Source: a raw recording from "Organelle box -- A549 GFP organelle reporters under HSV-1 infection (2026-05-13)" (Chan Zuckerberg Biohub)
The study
Live A549 human lung adenocarcinoma cells, each well carrying one GFP-tagged organelle marker, are filmed uninfected or infected with mCherry-tagged herpes simplex virus 1 at MOI 3. The collection allows organelles to be compared with and without infection. For this marker there are 9 uninfected fields (well D4) and 16 infected fields (well C4); fields of one well may overlap and are not independent replicates.

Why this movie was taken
It is one uninfected control field from well D4; no virus was added. Top left: GFP-tagged EEA1, marking early endosomes, as a maximum projection that may not span the cells' whole depth. Top right: label-free phase reconstructed from brightfield, one plane. Bottom left: the viral mCherry channel, one plane, which reports infected cells. Bottom right: Hoechst (DNA), one plane. Spinning-disk confocal, 0.352 µm per pixel. Only 8 frames, at 0, 3, 6, 9, 12, 15, 18 and 21 h after virus was added to the infected wells; cells can move, divide or detach unseen between frames. Fluorescence is reduced in size and shown at fixed contrast with gamma 0.7, so the brightest parts can saturate. Bleaching, drift and focus are not corrected. The field was not chosen for what it shows and may be uneventful.

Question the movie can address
What do EEA1-marked endosomes, cells and nuclei look like over 21 h without infection, and does anything change?

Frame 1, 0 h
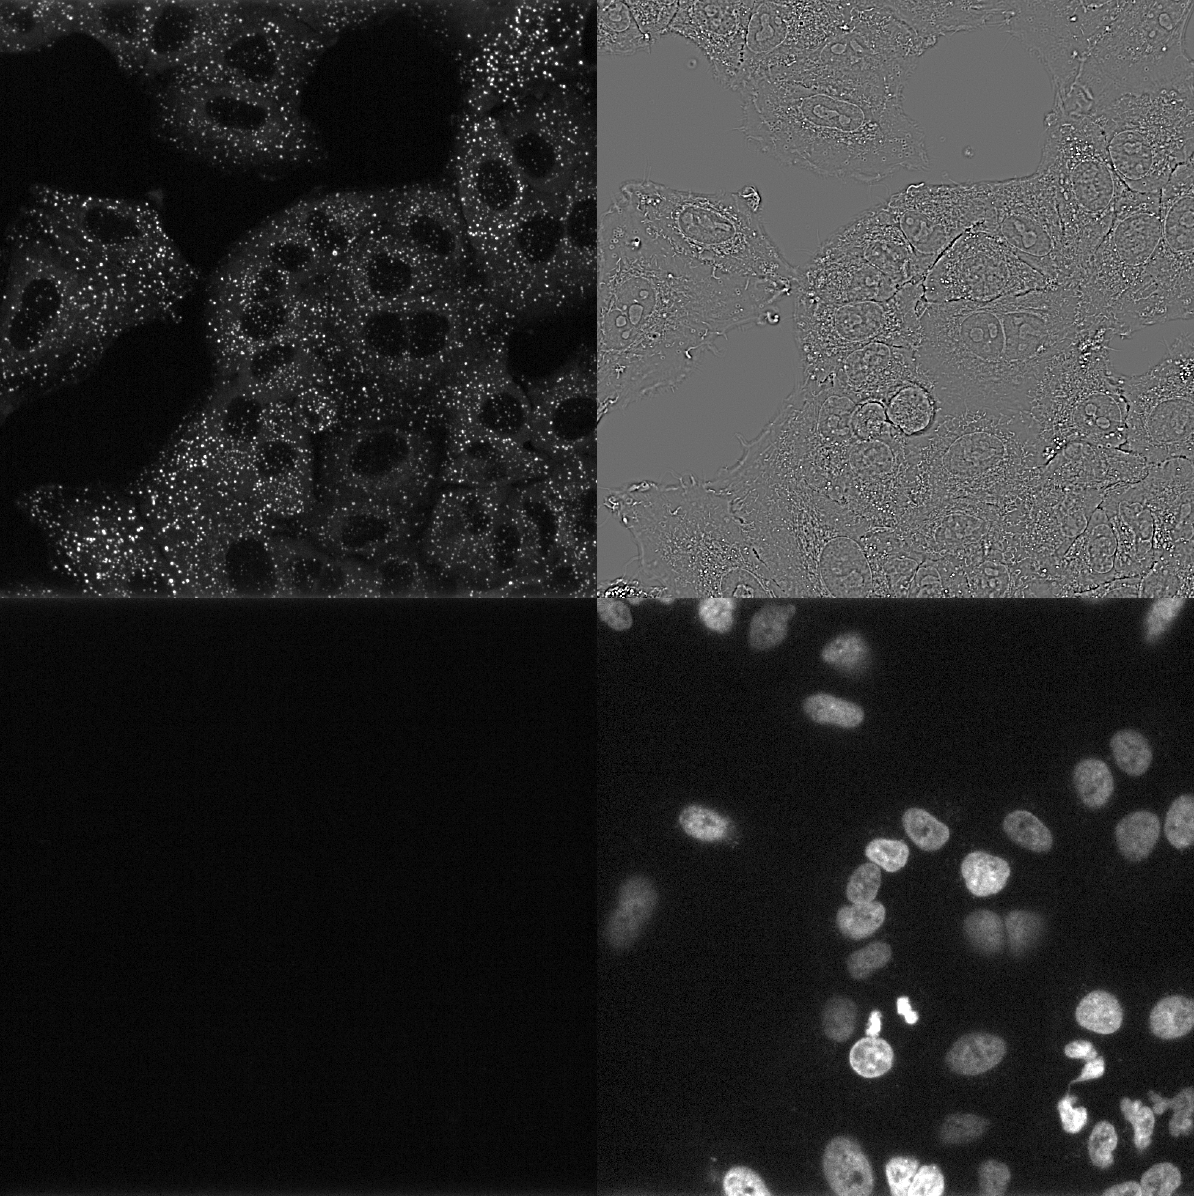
These are A549 lung epithelial cells, an aneuploid cancer line growing as flat, adherent islands with cell-free gaps still open between them. EEA1 is a Rab5 effector that binds PI3P on early endosomes through its FYVE domain and tethers incoming vesicles so they can fuse. Each punctum is therefore probably an early endosome or a small cluster, where internalised cargo is sorted for recycling or degradation. This well received no virus, so it shows how that compartment, the cells and their nuclei behave over 21 h without infection.

At the start, early endosomes are scattered as many separate puncta through the cytoplasm, over a dim haze that fits a cytosolic EEA1 pool, and nuclei are dark. Puncta are brighter in some cells, notably at two island margins, perhaps through differing expression. The mCherry channel is blank, as expected.

Most nuclei are smooth ovals with visible nucleoli, so most cells are in interphase. Two touching, rounded cells each hold compact, intense DNA, which suggests daughters finishing mitosis, though dying cells could look similar. Nearby, several nuclei are lobed, and a thin DNA strand appears to link two of them, possibly a chromatin bridge from faulty segregation. Two abutting nuclei elsewhere may belong to one binucleate cell.

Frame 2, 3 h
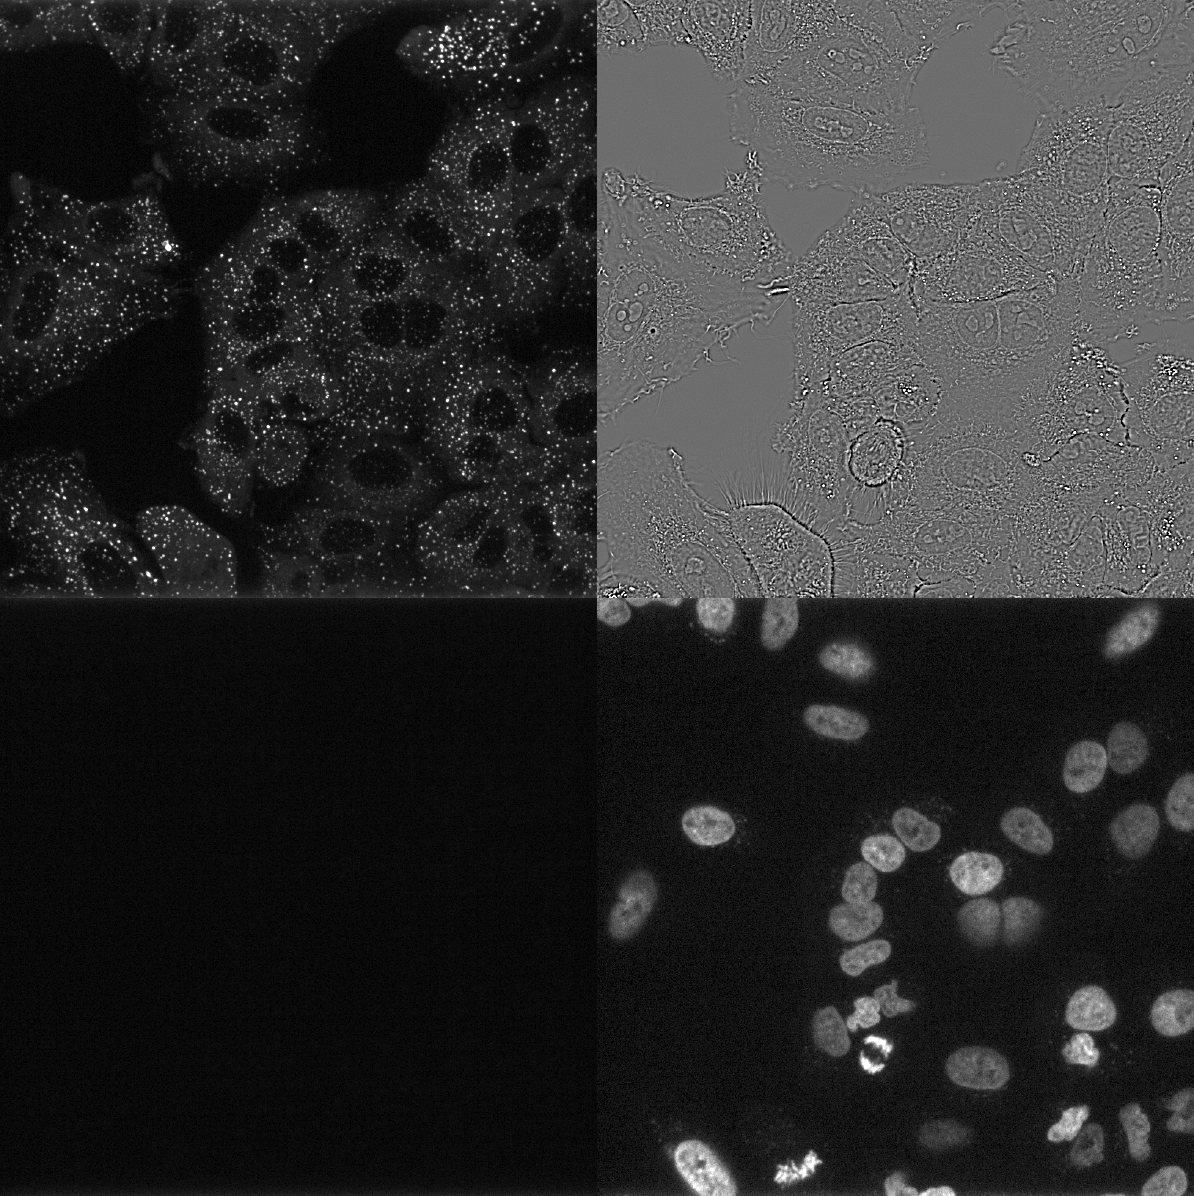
The culture is proliferating. The two rounded cells with compact DNA were daughters, not dying: they have flattened, and their chromatin has decondensed into dimmer, lobed nuclei, as expected when the nuclear envelope reforms after mitosis.

Just beside them, the round nucleus with coarse, bright chromatin at 0 h was probably preparing to divide. That cell is now rounded and its chromosomes form an open ring, which fits prometaphase or a metaphase plate seen end-on. A second cell, at the lower island edge, has clumped chromosomes and a shrunken body trailing retraction fibres; its withdrawal probably helped open the new gap beside it. Both mitotic cells keep EEA1 puncta over a relatively strong haze, so early endosomes persist through division, though rounding alone thickens the haze.

The thin DNA strand is gone, whether resolved, broken or out of plane. The abutting nuclei remain paired, supporting one binucleate cell. Elsewhere, endosomes stay scattered, an upper cell now meets the central island, and mCherry remains blank.

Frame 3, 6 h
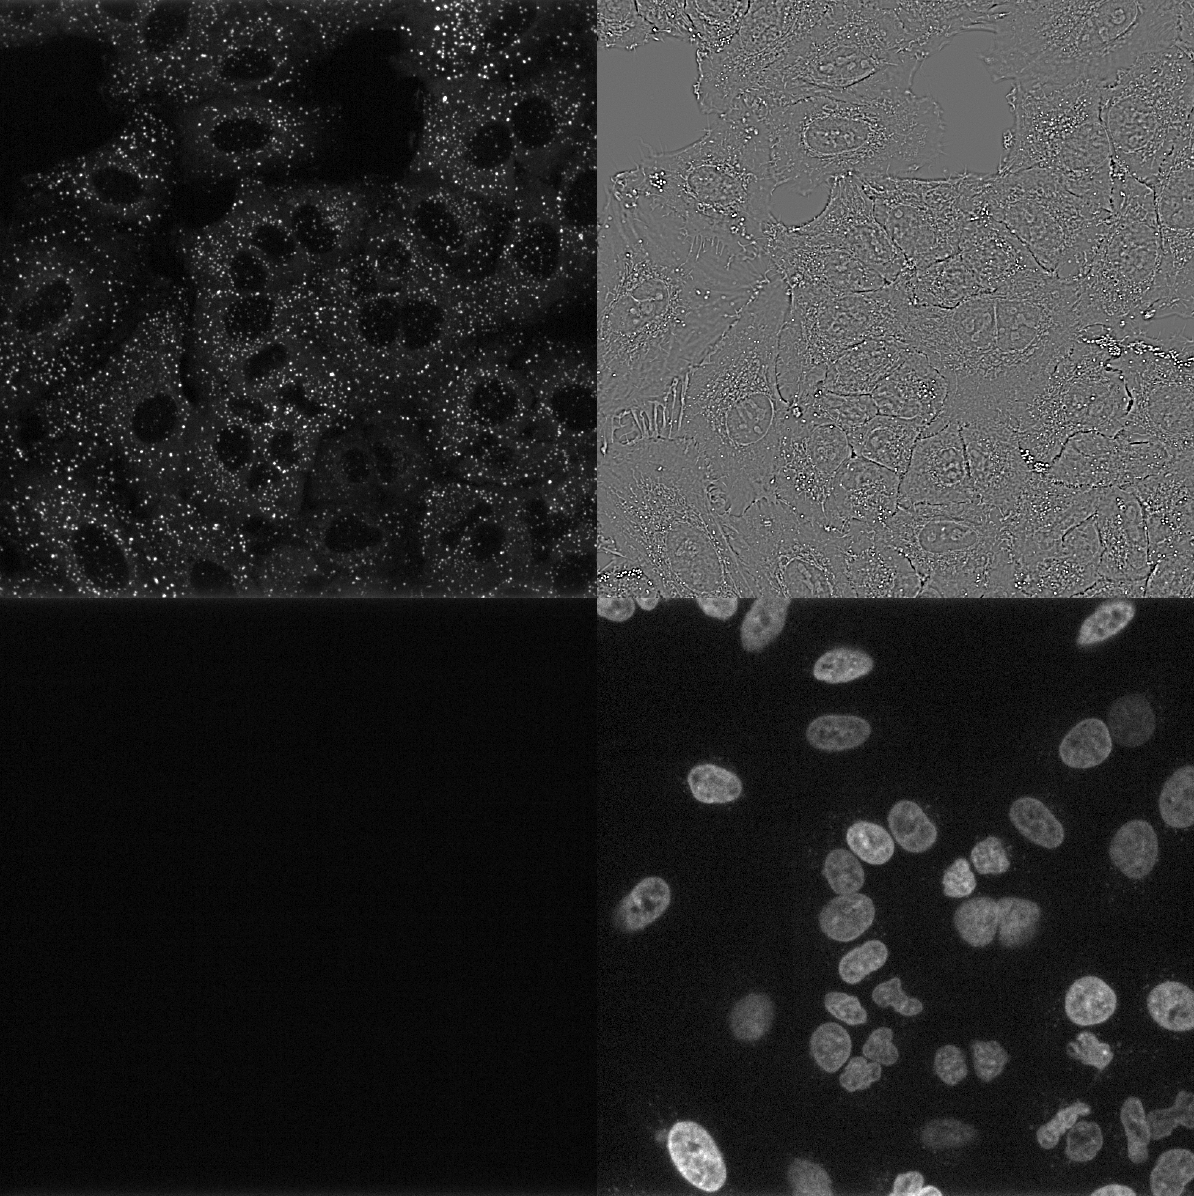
The culture keeps dividing and spreading. The cell with the chromosome ring has completed mitosis, leaving two small, lobed, decondensed nuclei. Two interphase cells, one above the abutting nuclei and one lower in the island, have each been replaced by a pair of small nuclei, so they probably went through mitosis between frames. In the lower pair a new border separates the daughters, and both have few EEA1 puncta like their parent, which fits shared inheritance of the endosomes and of low reporter expression.

One of the earlier daughters now has a smoother oval nucleus while its sister stays lobed, so irregular shape may be partly a passing early-G1 state. At the lower right a faint DNA strand again leaves the clumped nucleus toward the elongated nucleus below. The strand missing at 3 h was therefore probably out of plane, and this looks like a chromatin bridge between interphase sisters.

A flat cell now fills much of the gap left of the island. It may be a daughter of the lower mitotic cell that respread, with its sister at the lower edge, though this lineage was not seen. Endosomes remain scattered, with no sustained clustering, and mCherry remains blank.

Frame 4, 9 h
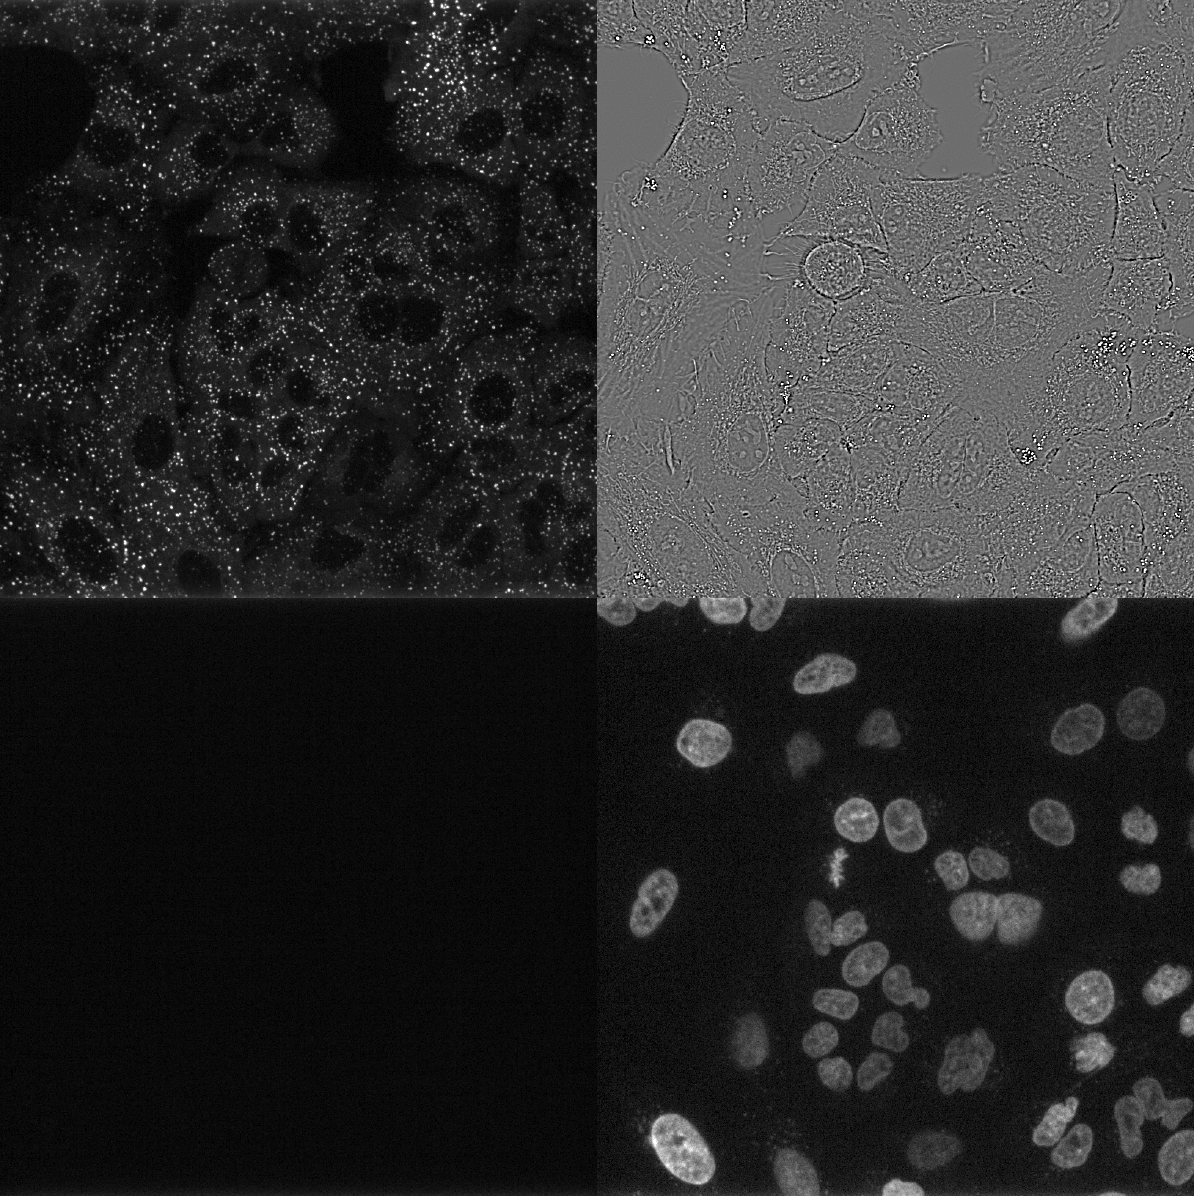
The culture is dividing briskly. The low-EEA1 daughters in the lower island now press together: their nuclei have enlarged and look like one folded mass in the DNA plane, yet a fine border still runs between them in phase. This fits two sister cells whose nuclei overlap at the contact better than a division that failed, although one plane cannot fully exclude a regressed furrow.

Elsewhere, single interphase nuclei in the upper cell, in the island's left column and at two places near the right margin have each given way to a smaller pair, so these cells probably divided between frames. In the left column a rounded cell holds a metaphase plate seen edge-on, with EEA1 puncta still present over its haze. The daughters above the abutting nuclei have become smoother, supporting a passing early-G1 shape.

The clumped nucleus at the lower right stays irregular, and its DNA strand now reaches nearly to the elongated nucleus of the cell below, about 10 µm away. A chromatin bridge from faulty segregation would explain both the strand and the distorted nucleus. In other human cells such bridges can outlast a delayed abscission and persist into interphase [PMC8699595].

Spreading cells have narrowed the gaps; endosomes remain scattered and mCherry blank.

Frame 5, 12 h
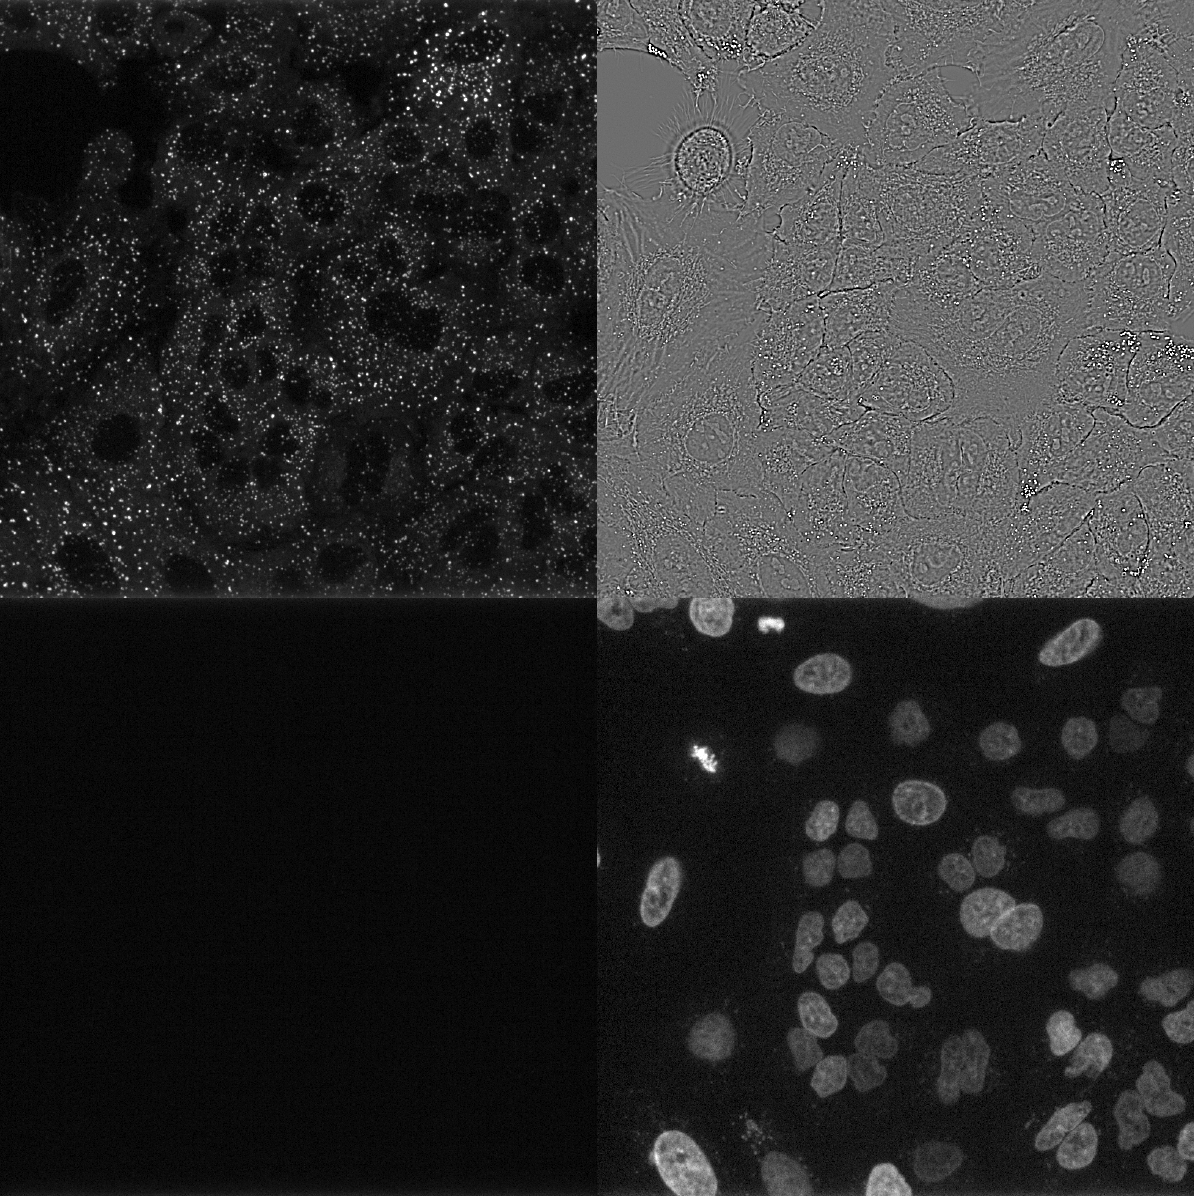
The culture is still proliferating and is closing into a sheet. The left-column metaphase cell has probably completed anaphase, and an interphase neighbour seems to have divided too, because four small nuclei now occupy that site. At the upper right three single nuclei have apparently given way to pairs, and at the lower right one large nucleus has too, with a border between the products; these divisions fell between frames.

Two more cells are in mitosis, each with a condensed chromosome plate. The one beside the remaining gap has rounded up, and retraction fibres radiate from it. These fibres probably keep it anchored and guide its respreading. It retains EEA1 haze and some puncta.

The nuclei of the low-EEA1 daughters now appear as two elongated outlines side by side, with a border still visible between them in phase, so they are probably separate cells in close contact. The thin DNA strand at the lower right is still faintly visible, roughly 12 h after it was first seen, so this probable chromatin bridge has lasted well into interphase. The older abutting pair now overlaps and has not divided.

Spreading cells have almost sealed the upper gap. Endosomes remain scattered, with the brightest still at the upper right, so repeated division has not visibly reorganised this compartment. mCherry remains blank.

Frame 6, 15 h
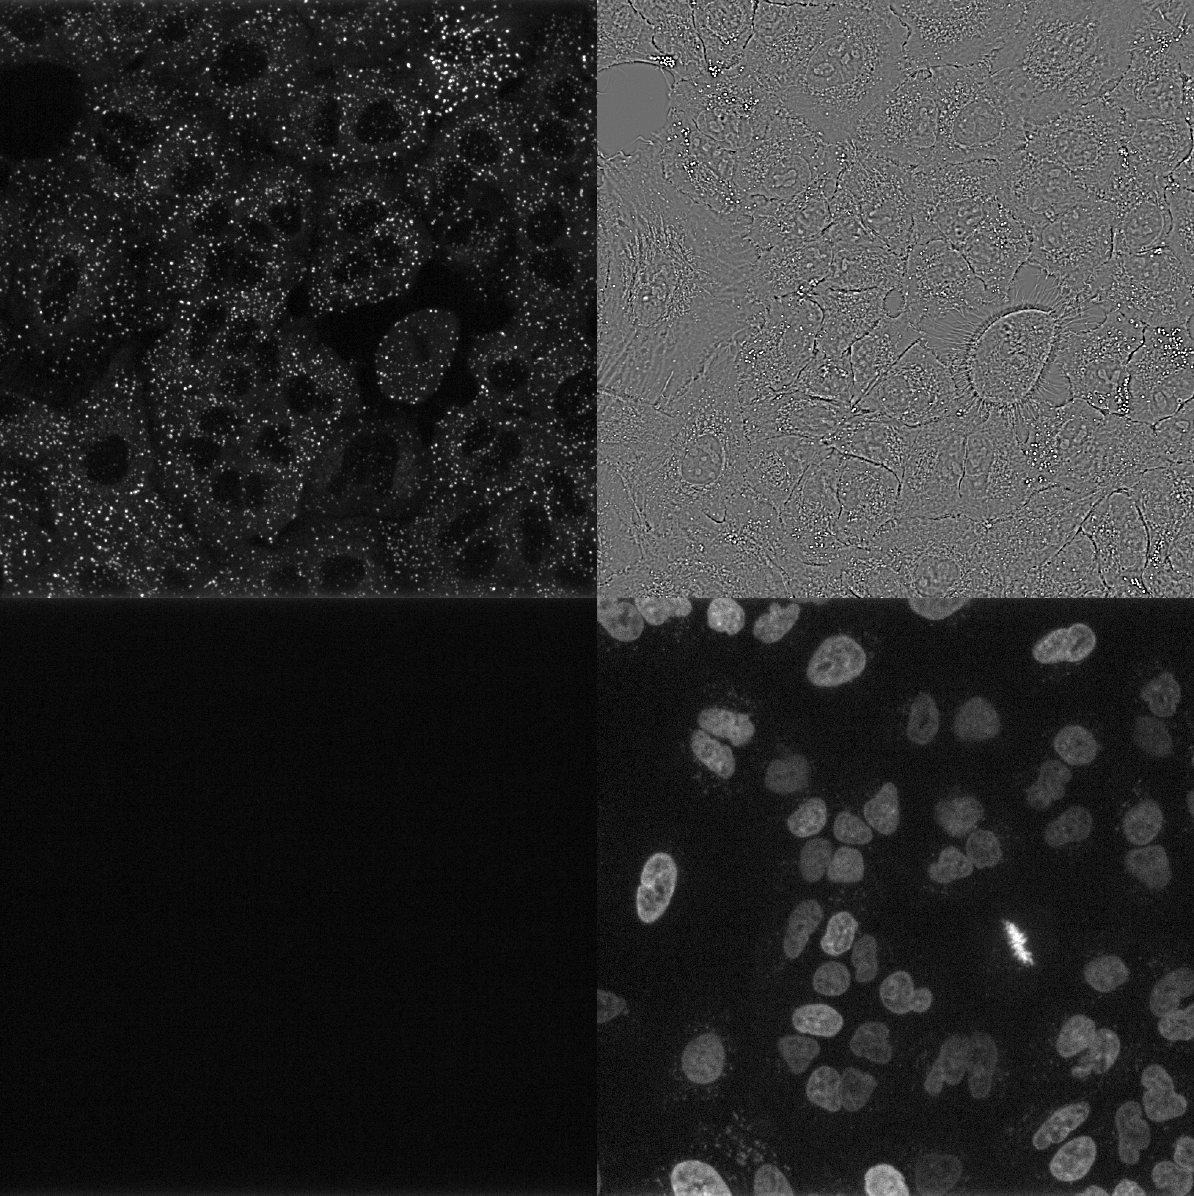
The older binucleate cell has entered mitosis, and both of its genomes now appear to share one spindle. In place of its two abutting nuclei lies a single metaphase plate about 16 µm long, seen edge-on in a large rounded cell with retraction fibres. Other binucleate human cells can divide this way in a bipolar mitosis, sometimes missegregating chromosomes and giving near-tetraploid daughters with one nucleus each [PMC5355243]. Its retraction has opened gaps in the sheet, while its EEA1 puncta persist, many near the cell edge.

Both metaphase cells from 12 h have probably divided, leaving interphase nuclei in their places. The pair beside the upper gap has respread, shrinking that gap further. The large, sharply outlined nucleus at the top of the central island has also given way to two smaller ones with a border between their cells, so it probably divided unseen.

The low-EEA1 daughters' nuclei overlap less, and the border between them is clear. Only a trace of the thin DNA strand at the lower right remains in this plane. In the upper-right cell, bright EEA1 puncta now cluster over a bilobed nucleus, possibly from local crowding or cell overlap. Elsewhere endosomes remain scattered and mCherry blank.

